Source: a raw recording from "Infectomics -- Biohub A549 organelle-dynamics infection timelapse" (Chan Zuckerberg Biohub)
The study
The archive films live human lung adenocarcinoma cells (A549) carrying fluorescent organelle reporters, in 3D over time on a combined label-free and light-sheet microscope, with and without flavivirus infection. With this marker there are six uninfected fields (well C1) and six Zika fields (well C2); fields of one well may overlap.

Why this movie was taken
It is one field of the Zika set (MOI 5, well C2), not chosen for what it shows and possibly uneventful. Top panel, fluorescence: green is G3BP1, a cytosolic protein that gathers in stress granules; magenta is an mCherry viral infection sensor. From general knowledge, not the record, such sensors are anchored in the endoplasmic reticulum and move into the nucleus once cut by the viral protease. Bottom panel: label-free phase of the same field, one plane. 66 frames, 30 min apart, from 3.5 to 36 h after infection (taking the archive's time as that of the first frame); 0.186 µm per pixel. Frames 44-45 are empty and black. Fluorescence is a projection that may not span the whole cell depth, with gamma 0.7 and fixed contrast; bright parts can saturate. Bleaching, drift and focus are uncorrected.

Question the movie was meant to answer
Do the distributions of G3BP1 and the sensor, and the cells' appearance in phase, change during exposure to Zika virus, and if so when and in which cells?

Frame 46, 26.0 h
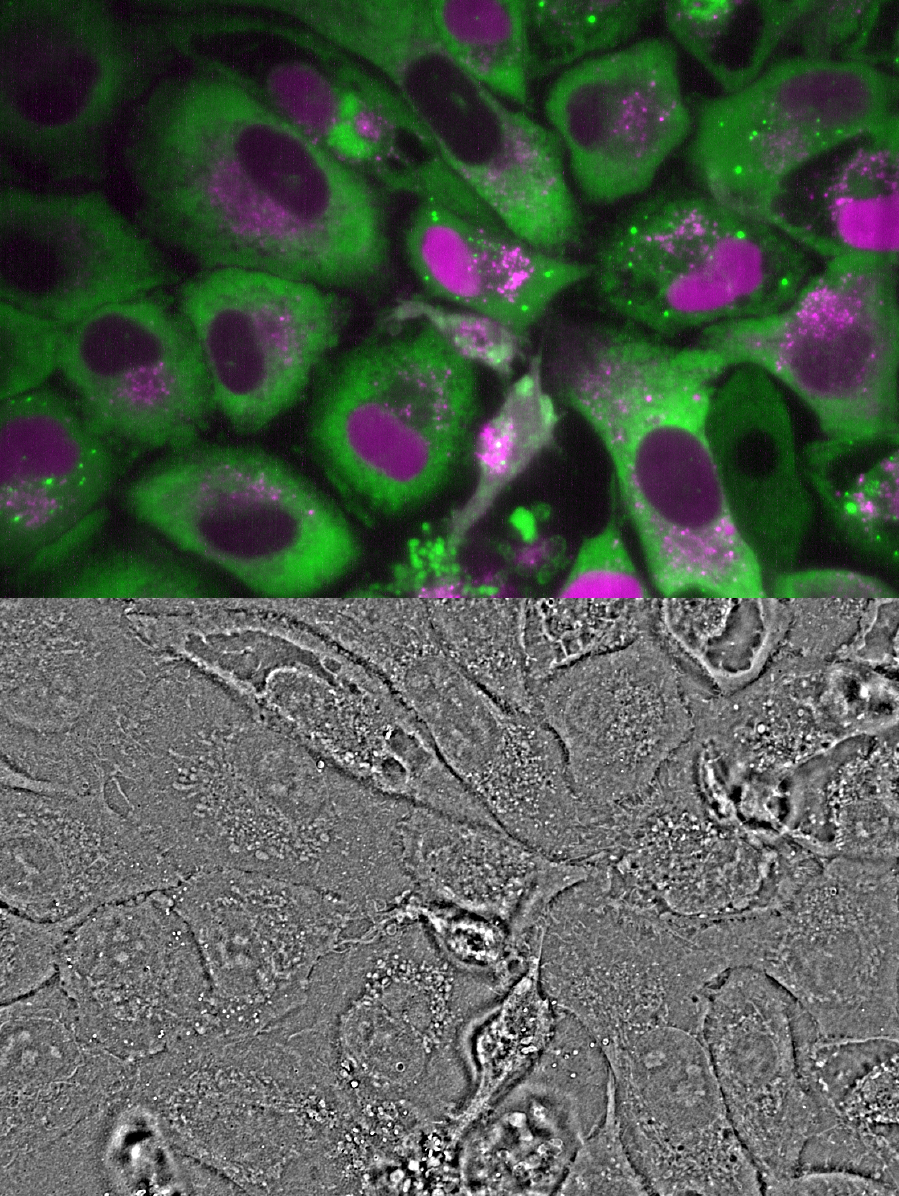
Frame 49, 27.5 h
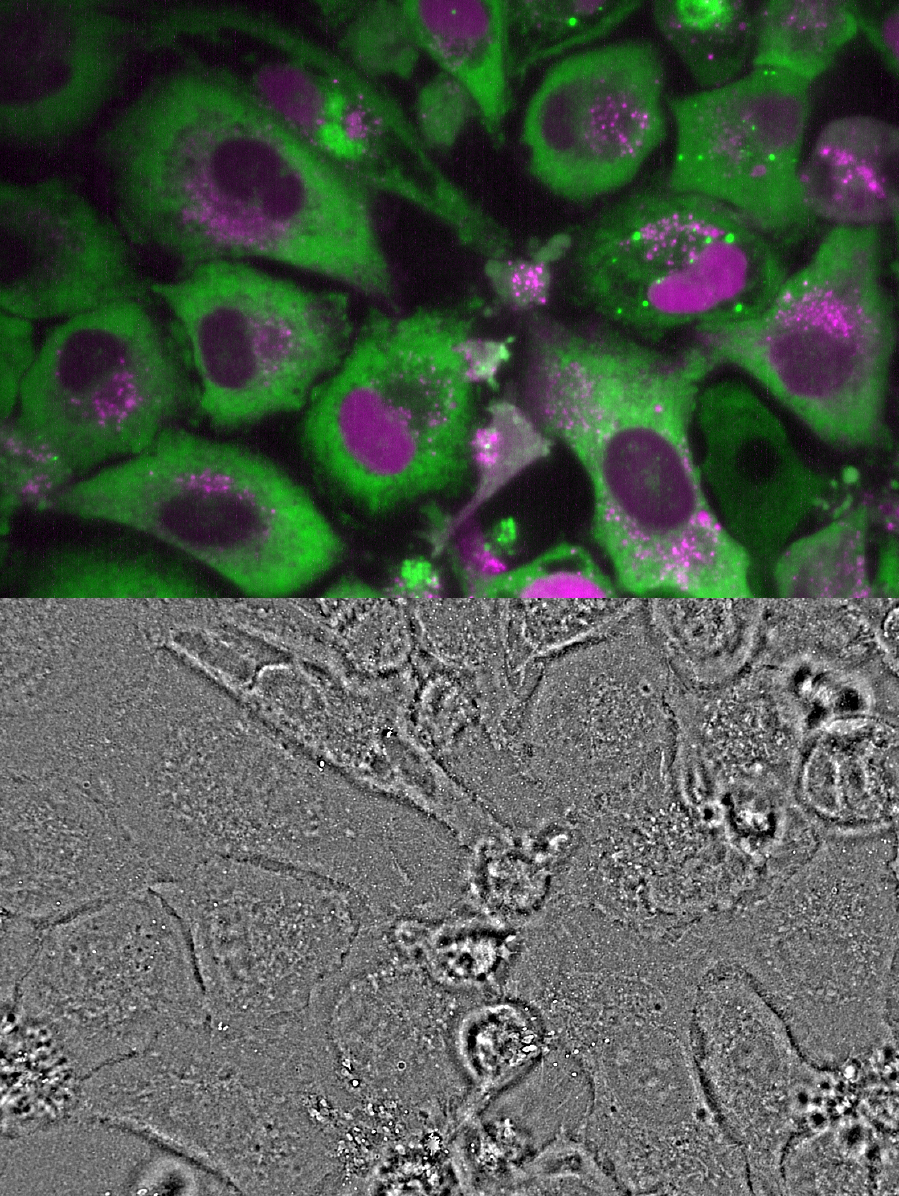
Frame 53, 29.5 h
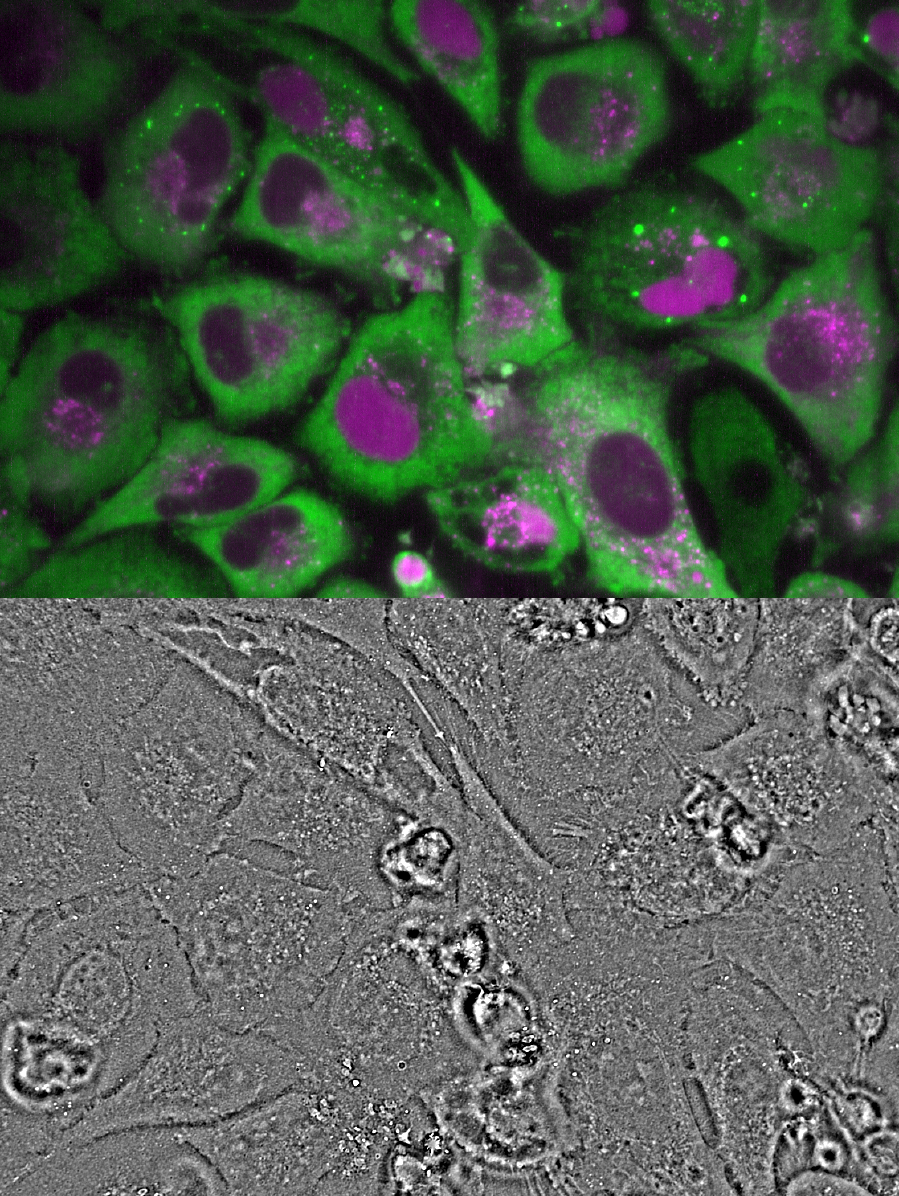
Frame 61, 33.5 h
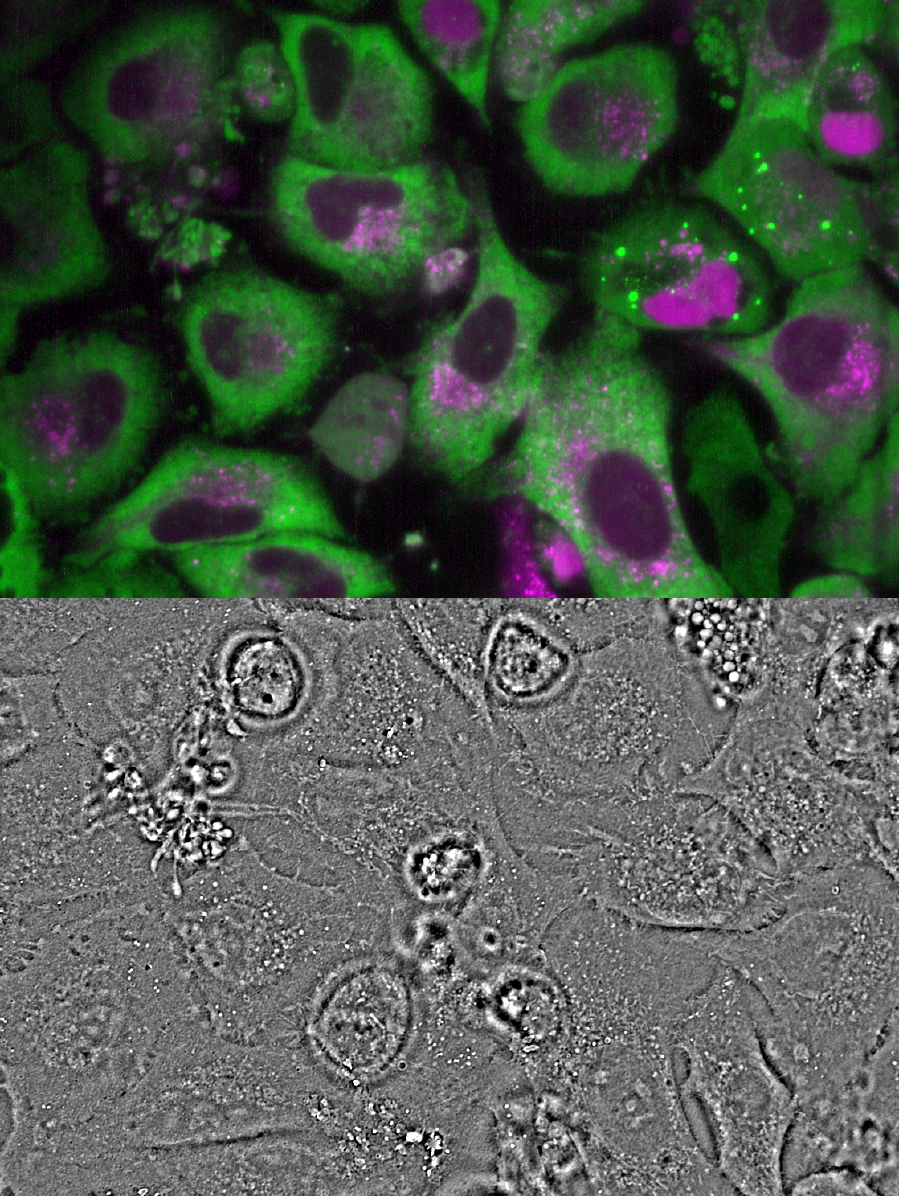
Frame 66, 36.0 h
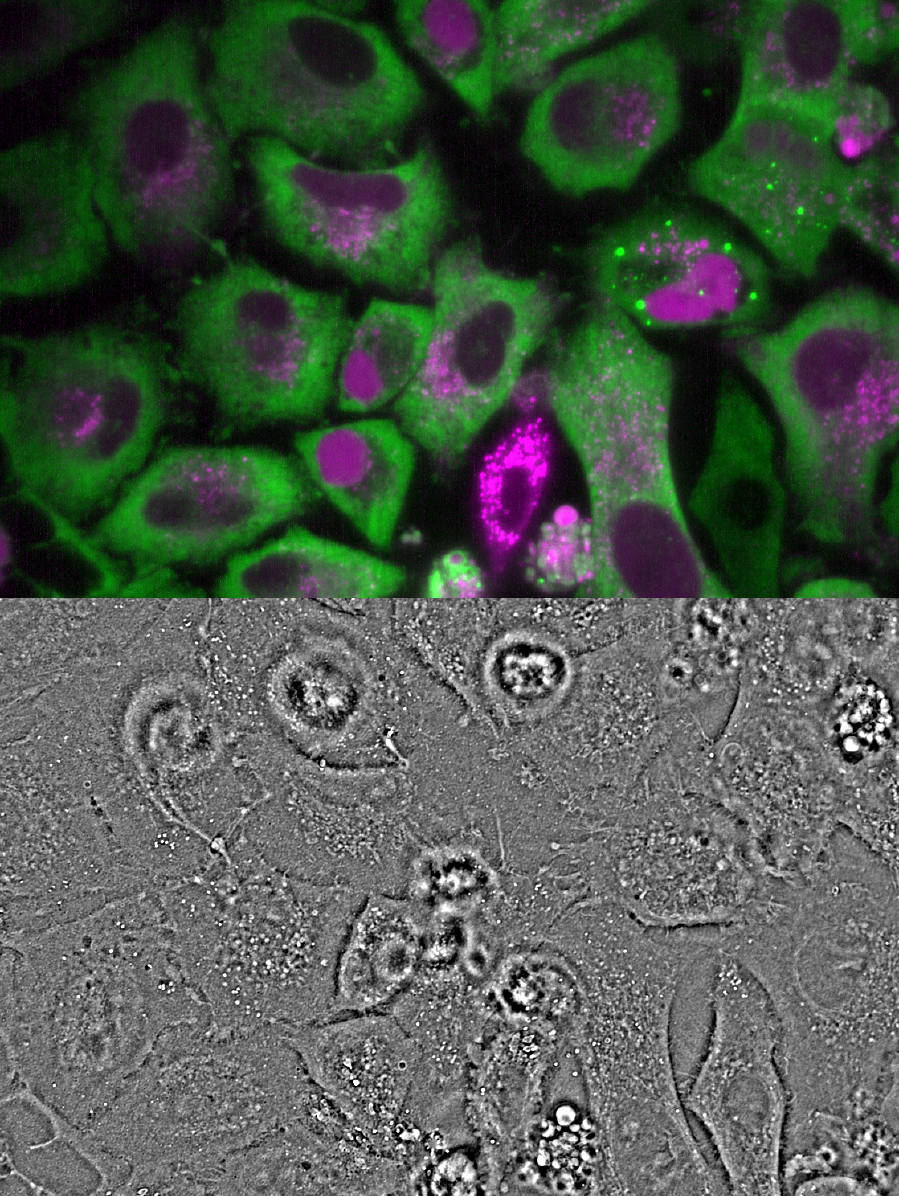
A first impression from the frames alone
The sensor-positive cell spends longer in mitosis than low-sensor cells. Frames: its nuclear barrier starts to fail by 32.5 h. The cell retracts by 33.0 h, is round at 33.5-34.0 h, elongates at 34.5 h and has two daughters by 35.0 h. That is roughly 2 h from barrier loss to cytokinesis. The two central cells at 6.5-7.0 h and the lower-left low-sensor cell at 28.0-28.5 h went from round to divided within about one interval. Established: Zika can disturb centrosomes and delay mitosis in neural progenitors. Inference: protease-positive cells may still enter mitosis but progress slowly. This is one cell at 30 min sampling, and late-culture stress or phototoxicity could also slow it.

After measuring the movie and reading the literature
Two strongly infected cells divided unusually slowly
In films of lung cells exposed to Zika virus, the only two dividing cells seen with a strong infection signal in the nucleus took one to two hours to divide, while 55 of 56 other cells took about an hour or less; two cells are too few to show that infection is the cause.

Two of two dividing cells with strong nuclear infection sensor were slow, against one of 56 others. What would decide the cause could not be run: a second infected well, finer sampling, a DNA label, an infection stain. Some tests came out against it: the excess of slow divisions in the Zika fields (3/34 against 0/24) is not significant, absolute nuclear sensor does not predict slowness, and within the Zika well, without the cell that suggested the idea, p is 0.061 or 0.18.

When a cell enters mitosis its nuclear barrier fails, the cytosolic protein G3BP1 floods in, and the cell rounds and cleaves. Sampled every 30 min, most A549 cells here are caught once in that state, so under an hour.

The event is real. The main cell's nuclear sensor had been rising since about 10-13 h. At 32.5 h the sensor had spread through the cell while G3BP1 was still kept out of the nucleus. At 33.0 h G3BP1 filled the cell; at 33.5-34.0 h it was round, in fluorescence and in phase; at 34.5 h it was cleaving; at 35.0 h there were two daughters. The bracket from G3BP1-barrier loss to cleavage is 1.0-2.0 h. Early sensor release is not abnormal: a fast cell shows it too.

Among 58 measured divisions, all 24 uninfected ones showed one undivided mitotic frame, including 11 after 24 h, so culture age or light alone does not explain it. The three slow Zika divisions were the main cell, a second strongly positive cell in C2_001000 (23-24.5 h), and a binucleate low-sensor cell in C2_000000. The last shows that slowness arises without strong sensor.

Sensor positivity as such does not slow division: two cells with weaker nuclear signal divided within one frame. If infection matters, strong or prolonged protease activity does, or sickness that goes with it. That is inference. So is a hold before chromosome alignment: neither slow positive cell shows a clear plate, but the projection could hide one and several fast cells also score low. An automatic search for other strongly positive cells entering mitosis found none but missed one of the two known, so more may exist.

The record has no paper. The nearest paper opened, PMC5180086, filmed abnormal mitoses in Zika-infected neural progenitors; the passages seen give no durations. What is left as new is the timing of division against a live protease sensor in a lung line, in two cells. It is a lead. Filming every 3-5 min with a DNA dye in several wells would decide it.

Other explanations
1. Chance or pre-existing slow cells (aneuploid, polyploid), about 35%. For: C8, low-sensor and binucleate, was equally slow; n=2; no significant excess of slow divisions in the Zika fields. Against: 0/24 controls; M7 and A8 have one nucleus of ordinary area (223 and 160 µm²).

2. General sickness rather than a specific action on division, about 15%. For: the automatic search for vanishing positive nuclei mostly found dying cells. Not separable here.

3. Late-culture stress or phototoxicity alone, under 5%. Against: 11/11 late uninfected and 6/6 late low-sensor Zika divisions at 24.0-31.0 h have at most one frame; C8 at 34.5 h is the exception.

4. Artefact, under 5%. The projection may miss depth, so it could hide a chromosome plate or blur barrier timing by a frame; it cannot make a round cell that is also round in independent single-plane phase for several frames and then cleaves. Display gamma and contrast do not affect timing (nuclei were linearised). Black frames 44-45 touch neither interval; they hide A8's daughters just after cleavage.

5. Different starting clock, partly true. Sensor leaves the nucleus one frame before G3BP1 enters in M7, and also in fast cell A7. On that same clock A7 takes 0.5-1.5 h and M7 1.5-2.5 h: the brackets just meet at 1.5 h.

6. Sensor overexpression itself. Fast cells with equal or higher absolute nuclear-region signal (M2 484, A2 312, E1 505, E7 895, E9 380) argue against total sensor, but theirs is not nuclear-enriched and may be uncleaved.

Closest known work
Nearest opened: PMC5180086 (by keyword). Zika-infected human neural progenitors with H2B-mCherry, filmed every 10 min, at least 500 mitoses per condition: more multipolar spindles, lagging chromosomes, micronuclei and progeny death, plus extra centrosomes. Same: live mitoses disturbed in Zika-infected cultures. Differs: neural cells, no per-cell infection sensor, and the passages seen score abnormality rather than duration. Left as new: only timing of division against a live protease sensor in A549, in two cells.

PMC5303270 (opened): Zika and dengue give extra centriolar foci and multipolar spindles, and Zika impairs spindle positioning, in HeLa and partly RPE-1, CHME-5, ReN; fixed cells, no duration in the passages seen.

PMC9093132 (opened): Zika triggers unscheduled mitotic entry and mitotic catastrophe in neural progenitors; milder in U-2 OS, Vero, HEK293. Fixed cells in the passages seen.

PMC12336820 (opened): ER-anchored protease reporter moving to the nucleus; no division in the passages returned.

Abstract only: PMC11296703, centrosome loss lengthens mitosis through the spindle checkpoint, a possible mechanism.

Ten searches of open PMC titles and abstracts found no report of slow mitosis in protease-sensor-positive A549 cells; an eleventh was refused. The reader's 'Zika delays mitosis' was not seen as a measured duration in what I read.

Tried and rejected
- Late uninfected divisions also slow: rejected, 0/11 after 24 h.
- All sensor-positive cells slow: rejected by A7 and B7.
- Slow divisions commoner in Zika than uninfected fields: 3/34 against 0/24, p=0.26.
- Absolute nuclear sensor predicts slowness: no, p=0.20-0.22.
- Main cell large or polyploid: not supported by area.
- Automatic plate score: too noisy to use.
- Automatic search for strongly positive nuclei that vanish, four Zika fields: 15 hits, of which only M7 is a mitosis by eye; the rest are death, tracking losses or perinuclear signal. It missed A8, so it recovered 1 of the 2 known cases and cannot rule out others.
- Not scored: A10 (first seen after black frames), B3, B8, B10, B11, D12 (edge, faint, overlapping). B4 looked like two frames but frame 21 already shows two cells.
- Found by eye at reduced size, scored unblinded by one reader. Four divisions (A3, A6, A12, C7) had no captured pre-division frame and count as fast.

